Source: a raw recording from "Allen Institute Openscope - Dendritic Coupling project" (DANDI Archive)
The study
Awake head-fixed mice, free to run on a wheel, watch Gabor-patch sequences or natural movies to which they were habituated and whose patterns are violated in later sessions. A dual-beam two-photon mesoscope records two depths of visual cortex at once, to compare apical dendrites with cell bodies.

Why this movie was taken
It is one of many recordings, not chosen for its content, and may be uneventful. Male mouse 690226 (Cux2-CreERT2;Camk2a-tTA;Ai93, 143 days old), primary visual cortex; GCaMP6f in layer 2/3 pyramidal neurons brightens when calcium rises with activity. Left: nominal depth 50 µm, aimed at apical dendrites (may include upper somata). Right: 184 µm, aimed at cell bodies. A bright cell can ghost at the same spot in the other panel. Blank screen 0 to 9.9 s, then regular Gabor sequences ('fixed' block; four 0.3 s images, 0.3 s blank, every 1.5 s) to 50.1 s; no violations. Running speed 0 throughout. Recorded at 9.5 Hz, 3 raw frames averaged per frame (about 0.31 s), blurring fast events; 160 frames. Authors motion-corrected and denoised it; contrast is fixed separately per panel, gamma 0.7. Scale not recorded; picture may be rotated or mirrored.

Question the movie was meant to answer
How does activity in each plane behave during blank screen and regular Gabor sequences, and how are the two planes related?

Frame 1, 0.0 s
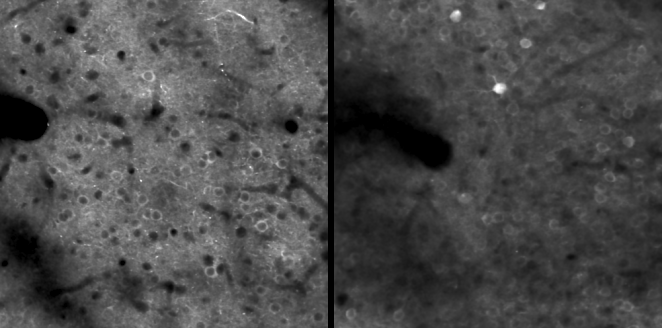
This is layer 2/3 of primary visual cortex in an awake, stationary mouse, sampled at two depths. Pyramidal somata here send apical dendrites toward layer 1. In general, visual drive reaches them largely through layer 4 and local inputs, while many feedback axons contact their upper dendrites. Spikes and strong dendritic events admit calcium, which brightens GCaMP6f. The experiment asks how cell bodies and dendrites behave first without patterned input, then during a familiar, predictable Gabor sequence.

The shallow plane holds dense neuropil, a fine mesh of labelled processes, with bright puncta and a few longer neurite segments. It also contains somata, so it is not purely dendritic: GCaMP6f fills their cytoplasm but is largely excluded from the nucleus, leaving rings. Dark round gaps are probably unlabelled cells, nuclei of dim cells or vessels in cross-section; the broad dark tracts are blood vessels, which lack indicator and shadow tissue below.

During this blank screen, most deeper somata are faint rings, consistent with low calcium, while a few are bright and filled, one with radiating processes. Those could be active, or they could simply carry excess indicator that has entered the nucleus; only change over time can distinguish these.

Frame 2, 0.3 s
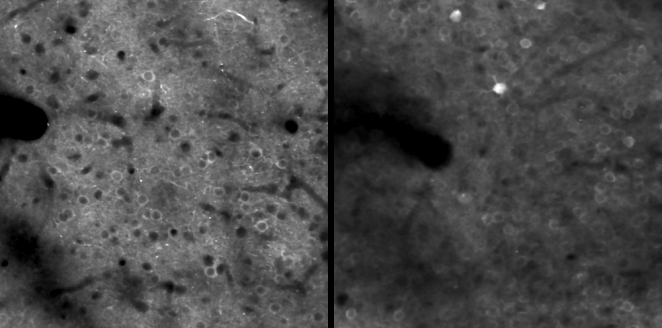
Layer 2/3 stays close to its resting pattern across this first third of a second of blank screen. No population-wide burst appears at either depth without patterned input. Sparse single spikes could still pass unseen, because averaging and denoising flatten small, brief transients.

One filled deep soma is already dimming, losing about a fifth of its signal above the resting ring in 0.3 s. In other work, GCaMP6f fluorescence after a brief burst falls by about half within a few tenths of a second, so this cell was probably caught on the falling side of a spike burst.

The brightest deep neuron, with its two or so proximal dendrites, holds its level instead, as do most other bright somata. Its steadiness leans toward either sustained firing or constantly high signal from excess indicator or chronically raised calcium, but one interval is too short to choose between them.

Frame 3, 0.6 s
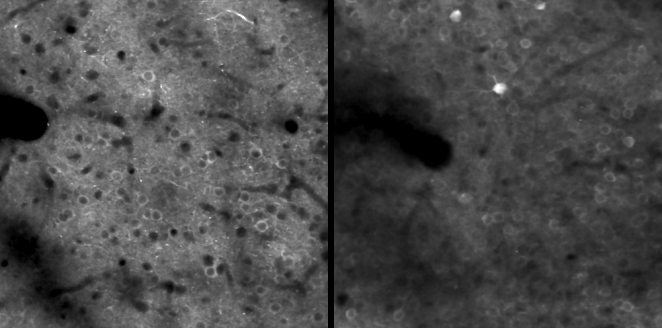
Layer 2/3 stays mostly quiet after about 0.6 s of blank screen, and the one clear change is a decay. The filled deep soma that was already dimming has now lost more than half of its signal above the resting ring, which fits calcium clearing after a spike burst that began before the recording. A second filled soma has only just begun to slip.

In the shallow plane, the ringed somata keep dark nuclei and steady rims, and the bright puncta and short neurite segments between them mostly hold their level. These neurites show no resolvable dendritic calcium event, and the unchanging puncta are more likely indicator-rich structures, such as boutons, spines or neurites crossing the plane, than synapses caught in a brief response.

The brightest deep neuron is still undimmed. A second steady interval further weakens the idea of an isolated transient there, but tonic firing and chronically high indicator signal remain open. The fading deep soma has no visible shallow partner, though one decay says little about coupling between the planes.

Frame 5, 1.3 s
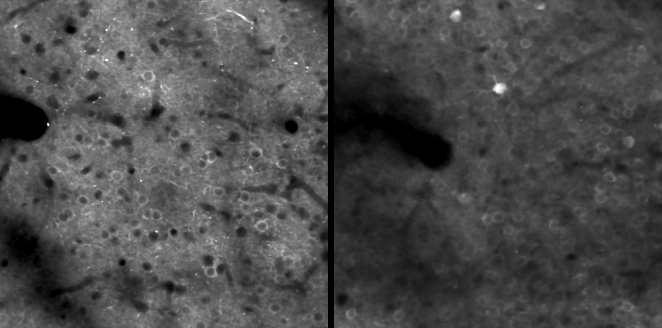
Layer 2/3 shows its first shallow event: a scattered set of tiny puncta brightens together during the blank screen. A few rise by 0.9 s, and many more stand out at 1.3 s, mostly in the neuropil above and beside the large vessel, with a couple farther off. Several line up in curved, beaded strings. The ringed somata and longer neurite segments barely change, so this is neither general neuropil activation nor a wave of somatic firing.

Strings of small spots rising together fit boutons along one or a few axons, in which each spike admits calcium at many release sites; active spines are another possibility. A small axial shift could also bring puncta into focus, and the spot at the vessel margin, possibly non-neuronal, brightens too. However, the steady rings argue against a large shift. A fade in place would favour calcium.

The brightest deep soma is steady, but two filled deep somata keep dimming, one of them now nearly back to a ring. No deep soma brightens with the puncta, so this shallow event has no visible somatic partner.

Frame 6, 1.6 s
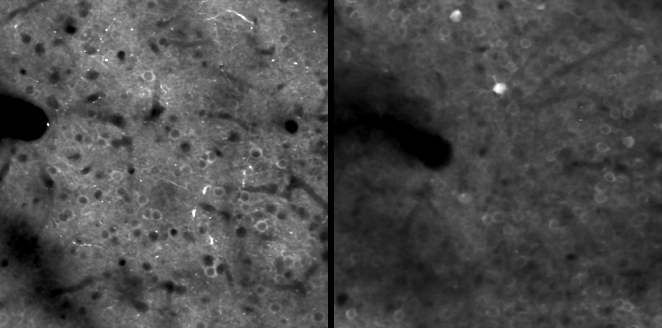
A strong calcium event has switched on in a cluster of shallow-plane neurites, still during the blank screen. Three short, thick segments that were faint at 1.3 s, one of them hooked, now shine brightly, together with a beaded strand beside nearby somata. Neighbouring ringed somata keep their brightness and focus, which argues for calcium entry over tissue movement.

The thick segments are probably dendrites dipping through the thin optical section. Their joint rise within about 0.3 s would fit branches of one neuron invaded by a spike burst, or a dendritic calcium spike, but several co-active cells could look the same. A thin beaded process farther off also brightens and is more axon-like; whether it belongs to the same cell is unknown.

No deep soma brightens alongside, so the parent cell body may lie between the planes or outside the field, or the event may be confined to dendrites. Most of the earlier puncta persist, so a brief bouton transient remains unproven.

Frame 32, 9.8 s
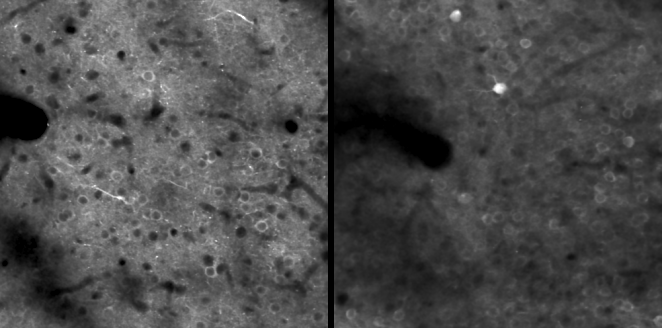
By the end of the blank, the 1.6 s dendritic cluster has faded, after firing a second time in the same arrangement at 3.2 to 3.8 s. Most scattered puncta had dimmed by about 2.5 s while the ringed somata stayed in focus. Fading and repetition in place support calcium events over tissue shift. Sparse activity continues: a shallow ringed soma flashes at 3.2 s, different deep somata at 3.5 and 5.7 s, and a neurite at the shallow plane's edge from 8.2 to 8.8 s. Neither plane's average moves by more than about 1%, so these are single cells rather than population events.

Now a long, straight process beside shallow somata switches on within one frame, with a fainter extension and a swelling near one end. It is probably a dendrite lying in the plane, filled by back-propagating spikes or a dendritic calcium spike. Gabors begin at 9.9 s, possibly inside this frame's averaging window, so whether it is spontaneous or evoked is unclear.

The deep soma that was fading at the start has burst again, near 5.7, 7.2 and 9.1 to 9.5 s, and dims by 9.8 s; no deep soma visibly joins the new dendrite. The brightest deep neuron remains steady, favouring excess indicator or chronically high calcium over discrete bursts.

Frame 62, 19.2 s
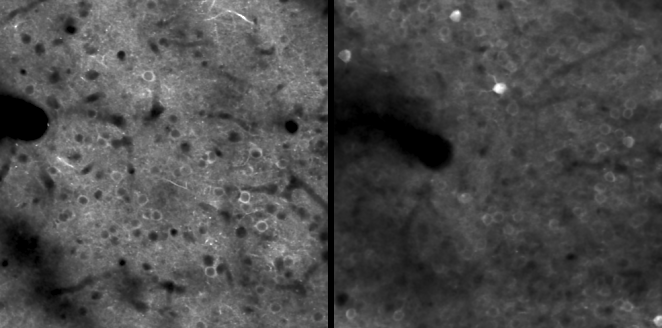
Gabor onset drives the first population-wide response. Calcium rises across about 90% of the tissue and peaks 0.8 s into the first sequence, near 10.7 s, lifting mean fluorescence by about 10% in the shallow plane and 7% in the deep one, against less than 1% in the blank. Neurites radiating from a bright hub beside the large vessel light up, and a distant shallow ringed soma flares with its process. Later sequences mostly evoke only 1 to 5%, as adaptation would give.

Sparse events ride on this. At 15.8 s and again from 16.7 to 17.6 s, a dendrite with a short side branch, a fork, a curved process and a beaded strand fire together and point toward one blurred glow, so they are probably branches of one neuron. The curved process runs past a ringed soma whose rim does not brighten. This neuron is silent at 19.2 s. Another shallow soma fires at 13.6 and 18.3 s, keeping a dark nucleus, as expected for a spike burst.

Deeper, a filled soma jumps at 13.6 s, its dendrites appearing, then decays over seconds, so it was not simply indicator-loaded. A soma at the tissue edge is bright for most of the interval but dips near 18.6 s. Their shared stimulus response does not show that particular dendrites and somata are coupled.

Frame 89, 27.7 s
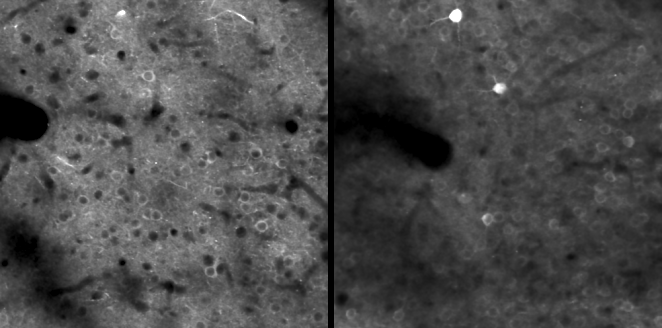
Layer 2/3 answers most sequences with a small population rise at both depths, while the cells that contribute most change. Through 21 to 24 s several shallow ringed somata, including the one that fired at 18.3 s, fire about 0.5 to 0.8 s into sequences, and the vessel-side dendrite stays nearly silent. It then fires again: it and a few neighbouring neurites rise at 27.1 s, peak at 27.4 s and dim by 27.7 s. A distant shallow ringed soma follows the same course. This dendrite's clear earlier peaks, near 10.7, 13.9, 15.1 and 18.3 s, also came 0.7 to 1 s into a sequence, so it is probably visually driven but unreliable.

Deeper, the soma at the tissue edge has gone dim, one soma fades after 26.2 s, and another brightens by 27.4 to 27.7 s. The filled soma that fired at 13.6 s climbs again in steps from 24.0 s, with dendrites clear at 27.4 s, so calcium is rising there.

The shallow spot directly matching this soma is either its ghost or a dendrite rising straight above it. A tiny shallow punctum far to one side, too far to be a ghost, rises and falls with it and could be a bouton on its axon or a distal dendrite. The vessel-side dendrite does not track the filled soma.

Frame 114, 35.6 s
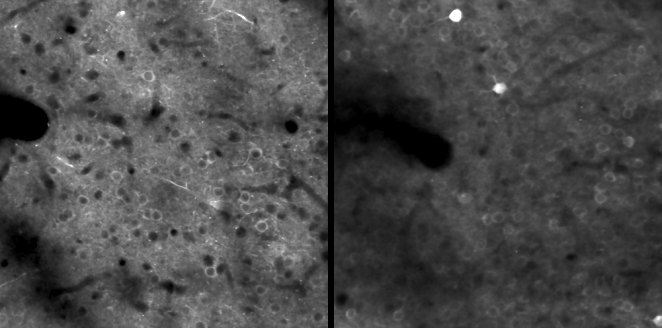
The neuron with the side-branched dendrite has fired strongly again, repeating its 17 s event. Its side branch, curved process, forked segment and beaded strand are bright from 33.7 to 34.7 s and fade together from 35.0 s, with near-identical time courses. They converge on a fan-shaped glow, which makes branches of one neuron likely; the curved process only passes its neighbouring ringed soma. The glow fades more slowly than the thin branches, as calcium would in a thicker trunk, branch point or soma just out of focus. Scattered puncta fade with them, supporting calcium in boutons or spines.

The branches are already bright in the frame that straddles sequence onset at 33.9 s, too early to be driven by that sequence's first image, and they do not rekindle by 35.6 s. In contrast, the vessel-side dendrite peaks near 30.3, 31.8 and 33.4 s, each 0.9 to 1 s into a sequence, joined on each by the same distant ringed soma, and starts rising again at 35.6 s, so it has a separate source.

Deeper, the soma that brightened by 27.7 s is again a faint ring, and a corner soma rises as the shallow event decays. The filled soma flares again from 33.4 s beside the branch event, but it was fading quietly during the 17 s event and had fired near 24 to 28 s without it, so it is an unlikely parent.

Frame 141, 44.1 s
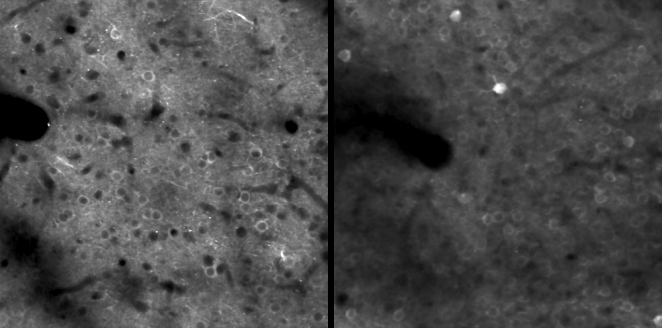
Layer 2/3 is still passing activity between small groups of cells late in the Gabor block, on top of a population rise of about 2 to 5% in the shallow plane with most sequences. The side-branched neuron fired again, more weakly, near 36.9 and 38.4 s, and has gone quiet. The shallow ringed soma silent since about 26 s resumed, with responses near 37.8, 40.7 and 41.9 s.

The vessel-side dendrite is faint at 42.9 to 43.2 s, rises at 43.5 s, peaks at 43.8 s and dims by 44.1 s. A distant shallow ringed soma follows the same course, as it has in several earlier sequences, so the two probably share visual input. The peak falls 0.9 s into the sequence, close to nearly all of the dendrite's strong peaks, so stimulus timing is well supported even though many sequences fail to drive it.

As these fade, a short branched process elsewhere in the shallow plane is rising at 44.1 s, probably a dendrite of another cell.

Deeper, the filled soma has decayed to its resting level, and its matching shallow spot has vanished, as either a ghost or its own dendrite would. One soma flashes near 42.9 s and two others are rising by 44.1 s; none peaks with the vessel-side dendrite, so coupling remains undemonstrated.

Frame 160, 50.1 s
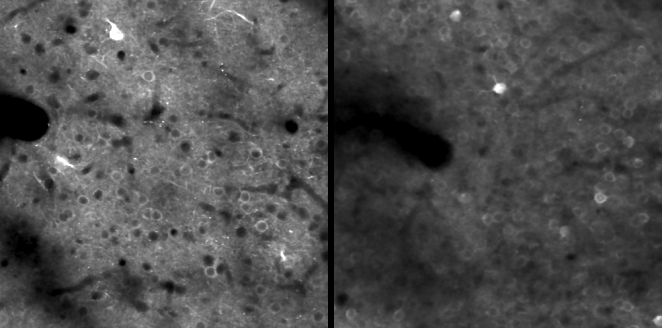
The final Gabor sequence evokes the strongest population response since onset, with mean fluorescence rising about 7% at both depths and peaking near 49.8 s, 0.9 s in. Its size could reflect recovery from adaptation, arousal or a better-matched stimulus; nothing here separates them.

The vessel-side dendrite, silent at 48.8 s, rises at 49.2 s, peaks at 49.8 s with several branches radiating from it and puncta, then begins to dim, again late in the sequence. A shallow ringed soma brightens at 49.5 s, then flares with an attached process by 49.8 s and stays bright at 50.1 s, as a strong spike burst invading a proximal dendrite would look. Its hidden nucleus probably reflects display saturation. The short branched process relights by 49.8 s. These were also among the strongest responders to the first sequence, so the same visually driven group has probably been recruited again. The soma's joint signal with its process is clear, but within one plane. A straight neurite beside it fades as it flares, so probably belongs to another cell.

Deeper, two somata brighten by about half by 50.1 s, one still rising, and another flashed at 48.5 s. They rise with the population, so none can be singled out as the partner of a shallow dendrite.

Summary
Layer 2/3 pyramidal neurons integrate local and visual input at the soma and feedback on upper dendrites; calcium entry during spikes or dendritic events brightens GCaMP6f. In the blank, both planes' averages stayed within about 1% and activity was sparse: two deep somata faded from earlier bursts, beaded puncta brightened at 1.3 s, a neurite cluster fired at 1.6 and 3.2 s, single somata flashed, and a long dendrite lit at 9.8 s, at the edge of Gabor onset.

Gabor onset raised calcium across nearly the whole tissue, by about 10% in the shallow and 7% in the deep plane at 10.7 s. Most later sequences evoked a further 1 to 5%, peaking about 0.6 to 1 s in, and the last sequence about 7%. Different cells carried these responses. A vessel-side dendrite with radiating branches, a distant ringed soma and a short branched process responded together in some sequences; other ringed somata did so in others. A side-branched neuron fired near 16 to 17, 29.6, 34 and 38 s without locking. A filled deep soma fired at 13.6, 24 to 28 and 34 s, decaying slowly to rest by about 42 s.

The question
Largely answered for activity, only partly for coupling. Both planes are sparse and flat in the blank. During Gabors both follow the 1.5 s sequence, and their mean signals rise together (correlation about 0.9), strongest at onset. The rise scales with tissue brightness and spares dark vessel, so it is not a screen light leak. A recording of the same mouse one day earlier has a similar onset rise but weaker locking, and one from another mouse has no clear onset rise, so this is not universal. Large brief population events have been reported in one of seven mice of this genotype (PMC5604087), but none appeared in the blank and these follow the stimulus, so visual responses are likelier. Shared drive and residual crosstalk both correlate the planes, so this does not show cell-by-cell coupling. No deep soma reliably followed the large shallow dendrites. Signals at the same spot in both planes may be ghosts.

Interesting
First, responding cells swap. One group of ringed somata responds near 21 to 24 s, falls nearly silent around 27 to 36 s, then resumes; the vessel-side group is nearly silent near 20 to 26 s and responds through 27 to 33 s. In a companion study with such Gabors, the shared orientation changed between sequences (PMC10192216), so tuning could do this, as could gaze, arousal or inhibition. The stimulus timing is convincing, the alternation moderately so, its cause unknown. Sorting responses by sequence orientation, with pupil and eye tracking, would test this.

Second, a side branch, a fork, a curved process and a beaded strand fire in near-identical fashion and converge on one slower-fading glow, independently of the stimulus. They are very probably branches of one neuron, whose trunk or soma lies just out of focus; back-propagating spikes or a dendritic spike could fill them all. Tracing through a z-stack and imaging the soma simultaneously would decide.

Third, a tiny shallow punctum far to the side of the filled deep neuron matches the time course of that neuron's dendrite (correlation 0.91, against at most 0.72 by chance shifts). It could be a bouton on its axon or a distal dendrite, the best candidate here for one cell seen in both planes, but it rests on three bouts of activity. By contrast, the brightest deep neuron varies by about 3% where it can be measured, favouring excess indicator or chronically raised calcium over bursts; moderately sure. A z-stack would test the first, targeted electrical recording the second.

